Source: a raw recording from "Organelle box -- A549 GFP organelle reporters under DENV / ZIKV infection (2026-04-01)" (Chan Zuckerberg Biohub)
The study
Live A549 human lung adenocarcinoma cells, each well carrying one GFP-tagged organelle marker (SEC61B, TOMM20, EEA1 or CLTA), were imaged in 3D every 6 h on a spinning-disk confocal, uninfected or infected with Dengue or Zika virus. The collection allows an organelle to be compared between conditions over time. For EEA1 there are 16 uninfected, 17 Dengue and 17 Zika fields, with two wells per condition.

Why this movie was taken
It is one uninfected control field, from well C1, not chosen for what it shows, so it may be uneventful. Left: GFP-tagged EEA1, a marker for early endosomes, as a maximum projection that may not span the cells' whole depth (gamma 0.7, fixed contrast, brightest parts can saturate). Right: label-free phase, one plane, of the same field. The scale is 0.352 µm per pixel. There are only 4 frames, at 0, 6, 12 and 18 h after the first; cells can move, divide or detach unseen between them. Bleaching, drift and focus are not corrected. No nuclear, membrane or infection channel is shown. Fields of one well may overlap and are not independent replicates.
Question the movie can be used to ask: without virus, what do the EEA1 signal (its distribution, number and brightness) and the cells (their shape, number and coverage of the field) look like over 18 h, and does anything change?

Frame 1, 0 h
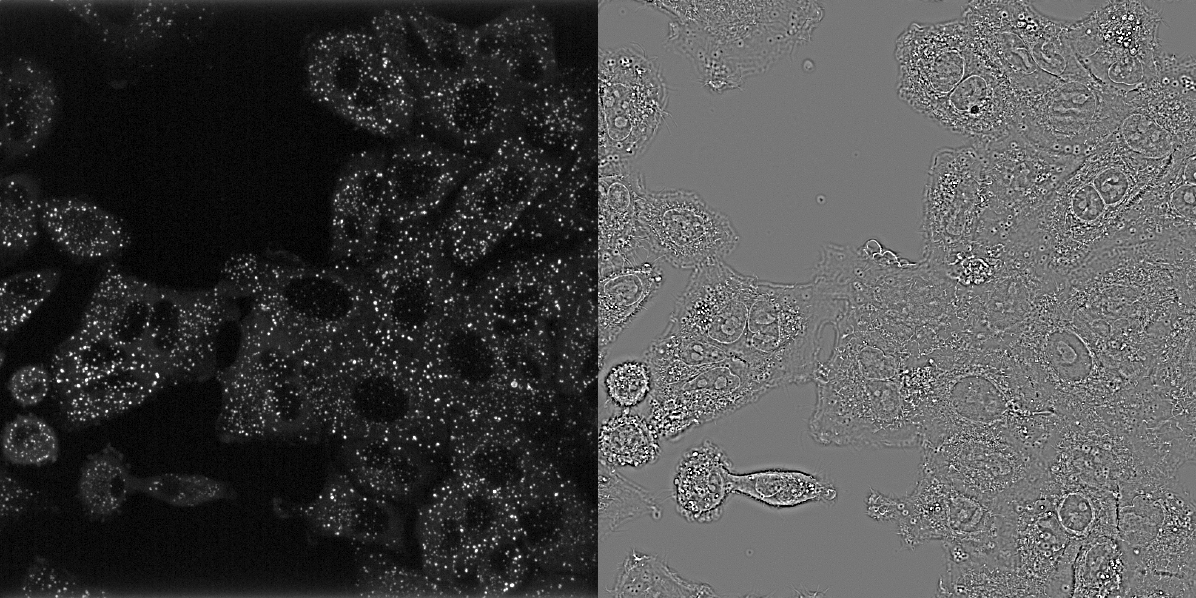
These A549 lung epithelial cells are sorting what they take up through early endosomes. In work on other cells, EEA1 is a long coiled-coil tether that cycles between cytosol and membrane. Rab5 and the lipid PI3P recruit it to endosomes (PMC12162657), where it captures incoming vesicles for fusion before cargo is recycled or sent on to lysosomes. In other cell types, Dengue and Zika pass through Rab5-positive endosomes during entry (PMC2592694, PMC7069030), so this uninfected field shows how much the compartment varies over 18 h without virus.

At the start, the cells carry many separate EEA1 puncta spread through the cytoplasm, with no single dominant perinuclear cluster. Puncta are sparse over the nuclei; those there probably lie above or below them in the projection. The faint haze between puncta is probably the unbound cytosolic pool. Neighbours differ: in the left-hand group, the cytoplasm around two adjacent nuclei, probably two cells, has larger, brighter puncta, which could reflect tagged-protein level, endosome fusion or cell thickness.

Most cells are flat and joined in an epithelial sheet on one side. The left-hand group already touches it through thin lamellae that enclose a small oval hole, and cells border open substrate into which they could spread or divide. One elongated cell in the sheet holds two tightly apposed nuclei. Two rounded cells at the left edge, about 15 and 20 µm across, keep their puncta and have bright diffuse EEA1; they may be in or near division, or weakly attached. A rounder cell and a spindle-shaped one share a narrow connection, perhaps as recent daughters, but one frame cannot show that.

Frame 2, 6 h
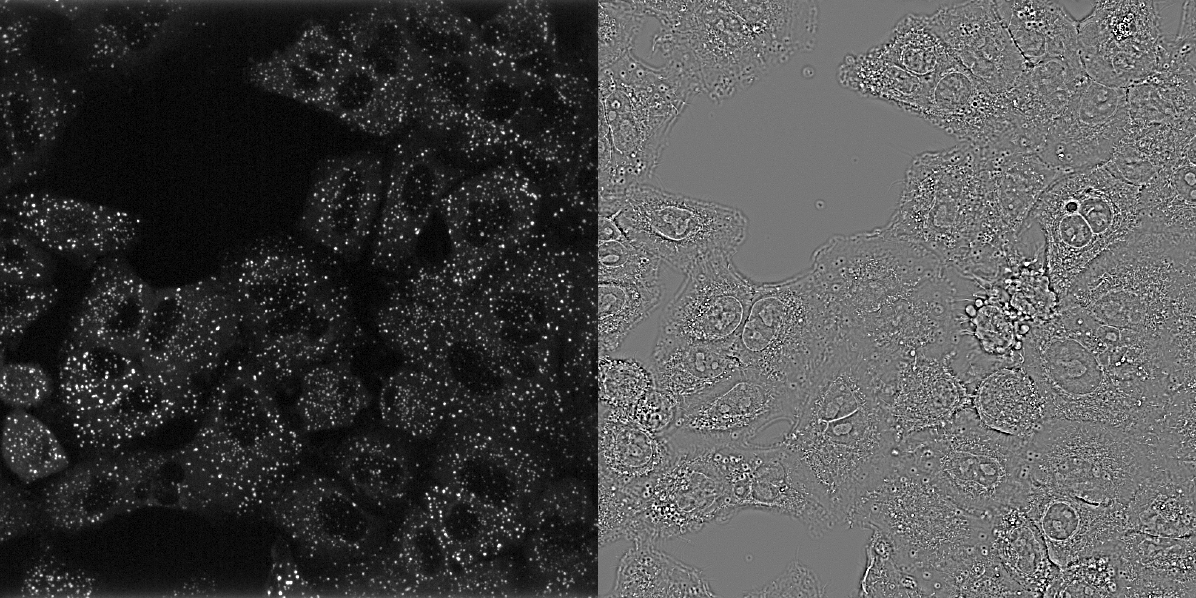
The A549 cells have spread and migrated into open substrate, as epithelial cells do at a free edge, probably through actin-driven lamellipodia and new cell-cell contacts; cell cover rises from about 75% to 86% of the field. The left-hand group, already in contact with the main sheet, now has a broad junction with it and the small oval hole between them has sealed. The gap below them has narrowed, and a group at the upper gap has pushed out a pointed front by about 20 µm. Where the rounder and spindle-shaped cells stood, flat cells now touch their neighbours; they are probably the same pair after spreading.

Within the sheet, two compact, rounded cells packed with small EEA1 puncta sit side by side. They may be daughters re-spreading after an unseen division. Beside them, two rounded, heavily blebbed bodies, each just under 20 µm wide, have appeared near a smaller granular body seen before. They keep fine EEA1 puncta and diffuse signal, so they have not lost their early endosomes. Blebbing accompanies apoptosis but also cytokinesis and re-spreading (PMC6391022), so dying cells or a dividing pair both fit.

Through this remodelling the early endosomes stay dispersed, without perinuclear collapse; puncta per cell-covered area are about unchanged. The bright-puncta neighbourhood keeps its large puncta, favouring a lasting local difference over a brief burst of fusion. The left-edge cells remain compact, though the lower one is broader and less round. Their bright diffuse EEA1 supports their being the same cells, which makes one prolonged mitosis unlikely.

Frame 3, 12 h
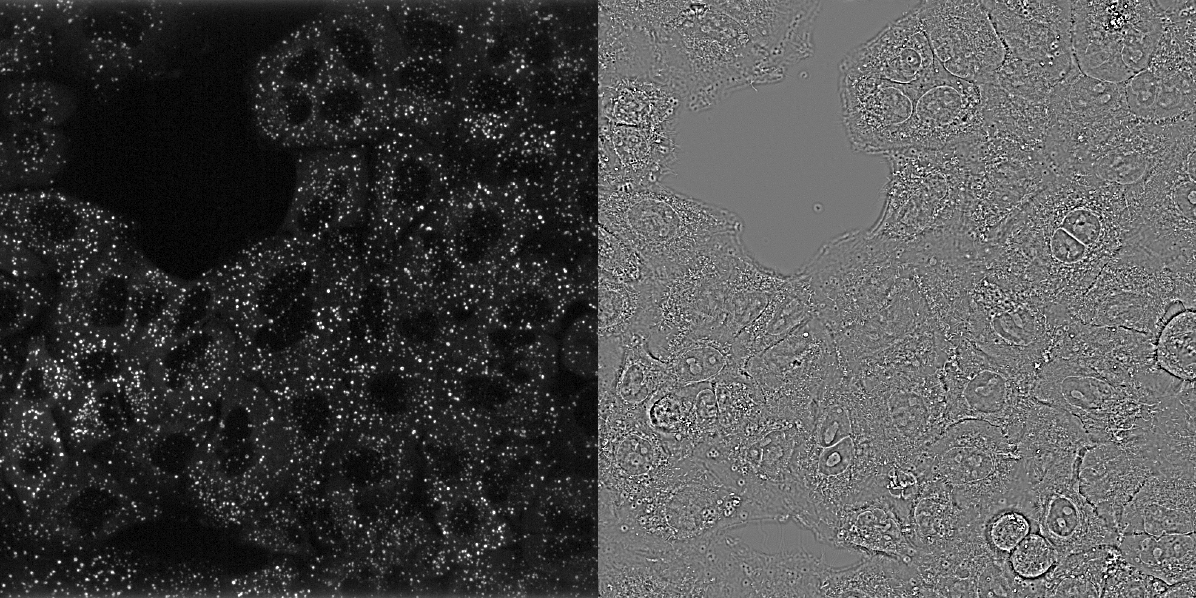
The A549 cells are closing their sheet, now covering about 91% of the field: the lower gap has shrunk to a thin remnant as cells on either side extend and meet, and the upper gap is smaller. At the upper gap, the left and lower fronts meet in a narrow, roughly V-shaped recess beside a protruding cell tip, while the pointed group has broadened into a compact lobe with little advance. Spreading, migration and division could all contribute.

Flat cells now occupy the place of the two compact cells in the sheet, supporting re-spreading daughters. The two blebbed bodies are also gone from among flat cells; they may have detached or been cleared, or flattened after a division, and the gap in time hides which. At the left edge, the lower of the compact cells, recognisable by its bright diffuse EEA1, is now flat and polygonal with a clear nucleus, so its earlier rounding was reversible. New rounded cells, a touching pair low in the sheet and one at the right edge, suggest mitosis. The pair sits over EEA1 signal as strong as its surroundings, with small puncta; the right-edge cell shows normal haze but few puncta, perhaps because it rises above the projected depth.

Early endosomes remain dispersed across most cells. In the left-hand neighbourhood, bright puncta now crowd beside nuclei in several compact cells, consistent with inheritance at division or with crowding that thickens the cells.

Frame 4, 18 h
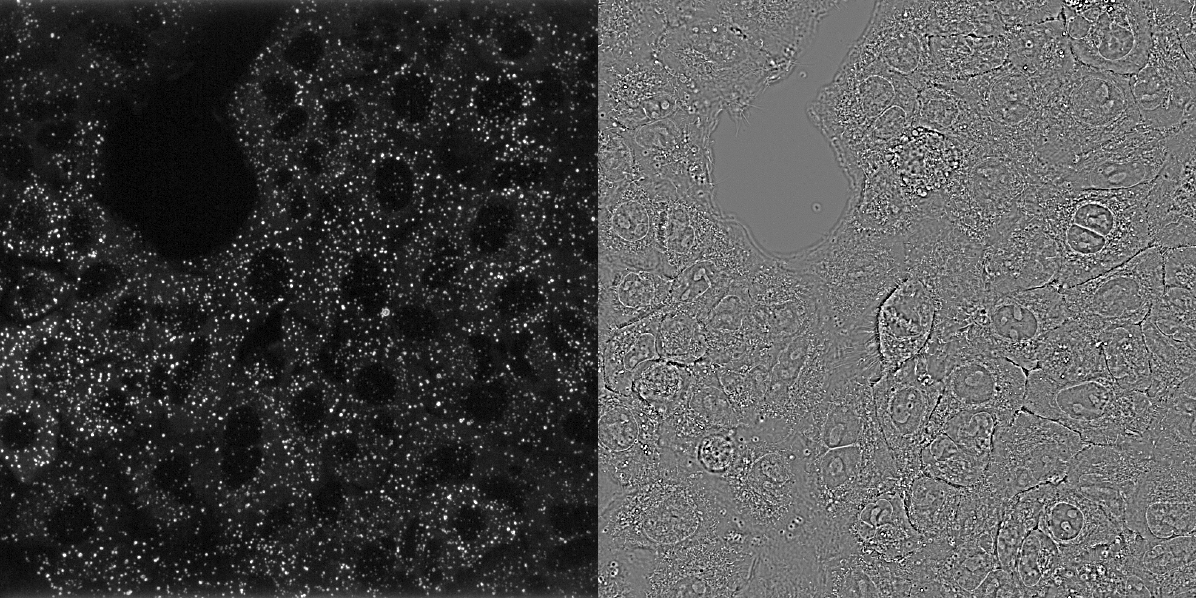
The A549 sheet is nearing confluence, with about 95% of the field covered: cells spread over the last of the lower gap, and the upper opening narrows as both sides advance, the left-hand cells and the opposing lobe each by roughly 11-12 µm. Its lower margin, now a smooth curve shared by several cells, moves less. Flat cells replace the rounded pair and the right-edge round cell, consistent with completed divisions, though tracking is lost. A new lens-shaped cell, with EEA1 puncta over it and fine fibres trailing from one side like retraction fibres, may be rounding for division. A granular, blebbed cell near the gap keeps its puncta and may be rounding or dying. Small granular round bodies about 12 µm wide lie among the left-hand cells, one with little EEA1; they may be dying cells or debris.

Two closely apposed nuclear pairs persist, the right-hand one recognisable since 0 h and the central one since 6 h. Each shares one puncta-poor zone, suggesting binucleate cells, perhaps after failed cytokinesis, or deeply lobed nuclei.

Early endosomes remain dispersed, without perinuclear collapse or a clear change in diffuse brightness. The left-hand bright puncta now spread across more area, following local cell rearrangement. Over 18 h, this uninfected field changes mainly in cell coverage, while EEA1 organization stays broadly stable; puncta per cell-covered area rise by roughly a tenth, mostly because thin, puncta-poor margins disappear.

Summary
EEA1 helps tether incoming vesicles to early endosomes, where cargo is sorted for recycling or degradation. In these uninfected A549 cells, EEA1 puncta stay scattered through the cytoplasm and sparse over the nuclei from 0 to 18 h, although the cells rearrange extensively. At 0 h, a sheet and several smaller groups, one already touching it through thin lamellae, border broad open substrate. By 6 h, that contact has broadened and two blebbed bodies, dying or dividing, have appeared with their EEA1 puncta intact. By 12 h, they are gone, the lower gap is a remnant, and new rounded cells suggest mitosis. By 18 h, flat cells occupy the rounded cells' places, the lower gap is covered, and one upper opening remains, at about a third of its starting area. Spreading and migration probably drive closure, with division contributing, but 6 h intervals hide the individual steps. Endosomes appear to be carried along and redistributed as cells spread, without the compartment collapsing toward the nucleus.

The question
Partly answered. All four frames show dispersed EEA1 puncta, without general perinuclear clustering or a clear change in diffuse brightness. Cell cover rises from about 75% to 86, 91 and 95% of the field. Detected puncta rise with it, from about 1,900 to 2,700. Per 1,000 µm² of cell cover they go from about 64 to 72, but away from the gap margins they are nearly flat (73 and 74), with only the brightest puncta somewhat commoner. Number per cell was not measured. Three other uninfected fields also gain cover and puncta density. Brightness varies between neighbours, most clearly in the left-hand bright cells. The cells change more: rounded and isolated cells at 0 h give way to a nearly confluent sheet at 18 h, with more nuclei apparently in view. Division and immigration cannot be separated. Saturation, uncertain projection depth, bleaching and focus limit brightness claims, and one field cannot represent all uninfected wells.

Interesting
1. At least two cells hold closely apposed nuclear pairs. The right-hand pair is recognisable from 0 h and the central one from 6 h, possibly 0 h, both to 18 h. Failed cytokinesis or lobed nuclei could explain this; persistence is fairly convincing, binucleation moderately so. DNA and membrane labels with imaging every few minutes would test it.

2. Bright puncta remain in one neighbourhood throughout, around two nuclei at first and later across several cells. A left-edge cell beside them keeps unusually bright diffuse EEA1 while it goes from rounded to flat, which argues that rounding alone does not explain its brightness. Inherited reporter level, larger endosomes or thicker cells remain possible. A lasting difference is likely, its cause uncertain. Lineage tracking, full-depth volumes and antibody staining of total EEA1 would separate these.

3. The upper opening has concave stretches from 0 h, a V-shaped recess at 12 h, and a smooth curved lower margin shared by several cells at 18 h. In other epithelia, concave edges favour purse-string closure and convex edges crawling (PMC12527913). Here both sides advanced by about 11-12 µm in the last 6 h, slightly more than the lower margin, so crawling alone may explain closure. Confidence is low. Live actin and myosin imaging, then laser cuts or separate myosin and Arp2/3 inhibition, would test it.

